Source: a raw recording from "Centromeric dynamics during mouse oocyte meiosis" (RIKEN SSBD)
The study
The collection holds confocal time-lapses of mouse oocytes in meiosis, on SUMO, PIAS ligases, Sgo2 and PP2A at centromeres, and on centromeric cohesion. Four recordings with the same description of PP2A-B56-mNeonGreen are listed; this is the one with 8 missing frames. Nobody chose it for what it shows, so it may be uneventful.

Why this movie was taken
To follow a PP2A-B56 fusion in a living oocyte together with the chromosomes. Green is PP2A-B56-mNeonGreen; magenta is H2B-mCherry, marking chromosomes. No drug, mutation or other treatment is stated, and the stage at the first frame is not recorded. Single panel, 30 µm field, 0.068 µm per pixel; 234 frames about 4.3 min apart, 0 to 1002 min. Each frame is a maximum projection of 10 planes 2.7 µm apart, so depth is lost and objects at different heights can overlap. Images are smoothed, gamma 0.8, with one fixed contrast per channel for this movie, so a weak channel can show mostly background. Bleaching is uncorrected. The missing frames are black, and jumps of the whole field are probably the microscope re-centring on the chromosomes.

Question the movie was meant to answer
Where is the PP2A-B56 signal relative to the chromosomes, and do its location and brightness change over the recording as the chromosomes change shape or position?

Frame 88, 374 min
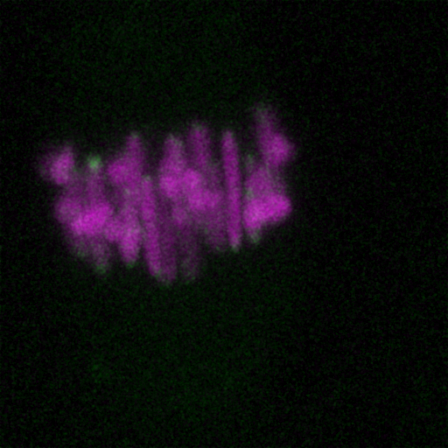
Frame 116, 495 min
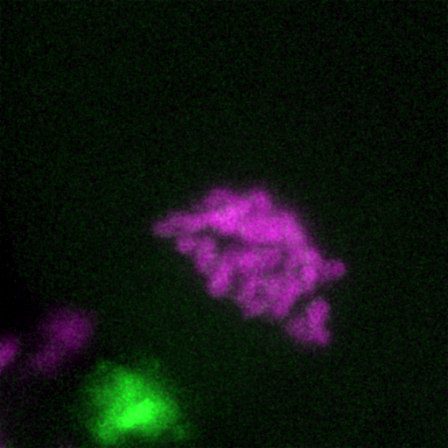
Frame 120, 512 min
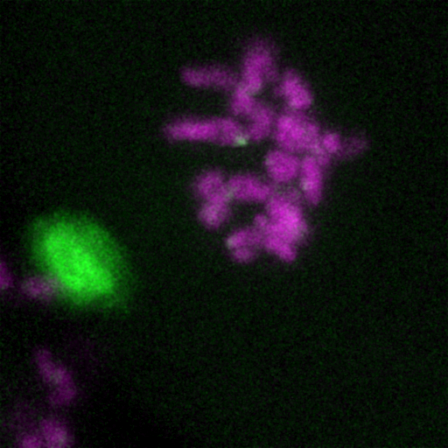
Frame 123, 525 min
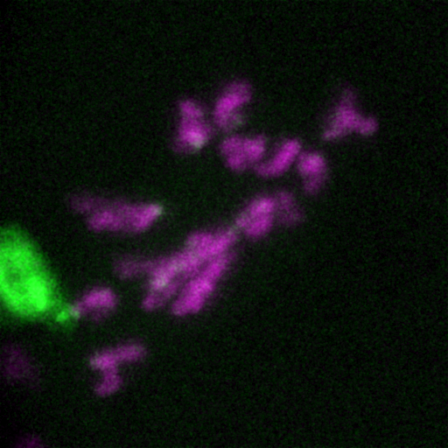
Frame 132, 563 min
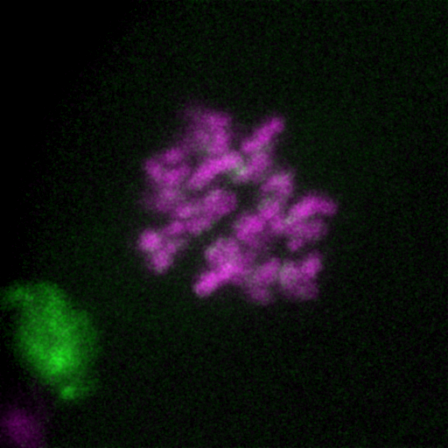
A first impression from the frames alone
The brightest PP2A-B56 pool assembles at the midzone and becomes an unusually large, long-lived oval. Faint midzone patches at 439 min become a line of about 15 µm, then a bar of 7 to 8 µm by 456 min, then an oval about 7 µm long that lasts about two hours while chromosomal foci are rebuilt. The early stage suits central spindle recruitment, which other cells achieve through KIF4A. Seven µm is large for a conventional midbody. Mouse oocytes are reported to make a specialised meiotic midbody with a cap, so the oval might be such a structure, with PP2A-B56 as a component. It outshines all chromosomal pools, so it may be a major phosphatase site during cytokinesis.

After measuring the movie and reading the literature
PP2A-B56 gathers at the oocyte's presumed meiotic midbody
In all three mouse oocytes that could be followed through the first division, a fluorescent phosphatase subunit (PP2A-B56) gathered on the middle of the spindle, was squeezed into a plug about 4 to 9 µm long between egg and polar body, and stayed there, brighter than on the chromosomes, for at least 80 to 160 minutes.

Untested first: no midbody marker, expression control or binding mutant was imaged, and none can be run on these files. What follows is about a tagged B56 in three oocytes from one imaging date.

In 3 of 3 oocytes followed through anaphase I, B56-mNeonGreen appears between the separating chromosomes and is compacted as the cells neck. In this oocyte a beaded line of 15.5 µm becomes a bar of 7.8 µm in about 13 minutes and then an oval seen for about 160 minutes, when it seems to leave the stack. L8 and L13 repeat the order for about 80 and 120 minutes, until the object leaves the field. The same threshold finds nothing in 603 readable frames outside these windows. The fourth movie is empty before anaphase.

Several measurements narrow the reader's wording. 'About 7 µm' is the faint outer extent of the oval; at half maximum it is 3.9 to 6.0 µm here. Per area it is about nine times brighter than egg chromosomes at its peak, with clipping, but only twice as bright by frame 140. Its total signal is below the chromosomes at frame 105 and again by frame 136. Chromosomal foci do return meanwhile, but modestly at first.

The projection could not produce the pool: the side view puts it at the neck between two chromatin sets, and it starts as separate spots. The projection could, however, produce its shape. A tilted ring, clipped in z, projects as a crescent, so the cups in L8 and L13 are not proof of the oocyte's midbody cap. L8 curves away from the egg and flattens. L13 does not flatten cleanly, and the main side view curves toward the egg at frames 108 and 114. I have lowered the cap reading to one in five. No averaging was applied, and saturation affects brightness ratios, not position. Frames 107 and 108 have matching lengths at all thresholds.

Seen: place, compaction, persistence, repetition. Inferred: that this is central spindle and then midbody or remnant. MKLP1-GFP follows the same path in mouse oocytes and remains at metaphase II. Recruitment through KIF4A is untested; Cyk4/RACGAP1 is as plausible, since its Plk1-phosphorylated form binds B56 subunits and it is in the oocyte ring and cap.

The nearest opened paper, PMC5586252, already places a B56 subunit at the HeLa midbody. What is left as new is the live time course of tagged B56 at this site in mouse oocytes. The source paper could not be opened, so even that may be visible in its Fig S2B. This is a new case of a known kind; co-imaging with MKLP1 in finer z-stacks, and staining of endogenous B56, would decide the rest.

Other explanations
1. B56 also in the oocyte-specific midbody CAP (about 20-25%, lowered).
For: L8 has a crescent away from the egg chromosomes, curvature -0.15 to -0.23 per µm at frames 112-118 (except -0.151 to -0.157 at the ends), falling to -0.03 to -0.05 at 124-126. Linear signal in L8 frames 113-115 is 0.23-0.24 on the egg-side third against 0.94-1.00 on the far third. L13 frame 112: -0.16, bright offset +0.86 µm.
Against: in L13 curvature does not resolve: -0.03 at frame 117, -0.10 at 119-120, -0.07 at 128. In the main side view curvature is inconsistent: -0.086 at 106, +0.056 (toward the egg) at 108 and 114, -0.08 at 122-124, with the bright bar on the egg side at 107-108. A tilted ring clipped by the z-stack would also give crescents; L13 lost and regained the object in z around frames 109-111. The test needed (isotropic z-stacks with MKLP1) cannot be run on projections.

2. Overexpressed fusion trapped or aggregated at the neck (about 10% as main cause; partial exaggeration quite possible).
For: tagged protein, very bright, stray green specks in L13.
Against: begins as ordered midzone spots and compacts with the furrow in 3 of 3 cells; rim and bright centre in L13. No expression control.

3. Debris, neighbouring cell or display artefact (under 2%).
Against: 3 of 3 cells at the same stage, 0 of 603 readable frames outside the windows, little red.

4. Cytoplasm concentrated in the bridge (under 3%).
Against: discrete spots first, far above cytoplasm.

5. KIF4A as recruiter: cannot tell.

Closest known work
NEAREST: PMC5586252 (opened). PP2A catalytic and A subunits and B'γ1 (a B56 isoform) at the dark zone and bulge of the HeLa midbody, like Cyk4; B' depletion leaves furrows little ingressed. Same: B56 at the midbody. Differs: fixed human mitotic cells.

PMC10654508 (opened). Mouse oocyte midbody; MKLP1-GFP from midzone to midbody, cap at about 1 h, cap gone by 2:20, signal kept at metaphase II. Same: cell, place, sequence, persistence. Differs: PP2A not in the passages read.

LEFT AS NEW: only the live time course of a tagged B56 at this site in mouse oocytes, 3 of 3 cells.

PMC7108865 (opened, passages): KIF4A motifs that bind B56; cites the anaphase central spindle. Human cells.
PMC4274259 (Bastos 2014, KIF4A and PP2A-B56): not in the open collection; known only through citations.
PMC7072534 (opened by keyword): review of B56 in oocyte meiosis I; no matching passage for midbody, midzone or central spindle.
PMC10602078, PMC7787666, PMC5432312: seen in search only.

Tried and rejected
- One-cell debris or artefact: rejected, 3 of 3 cells.
- Bleed-through: rejected, little red.
- Disappearance at frames 142-145 as disassembly: not supported, probably left the stack.
- 'Unusually large': not established. Length is threshold-dependent (3.9 to 6.0 µm at half maximum in the main oval), and I found no published midbody size in the passages read.
- Cap from curvature: inconclusive, two of three movies do not give a clean rise and fall.
- Axial reach values in a check where the axis crosses chromatin or the object nears the edge (for example main 111, 124, most L8 frames): invalid, not used. The printed value 255 for chromosomal green at main frame 108 is mask contamination.
- L6 as a control: rejected, different contrast, empty after about frame 54; its large green area in a check is cytoplasm.

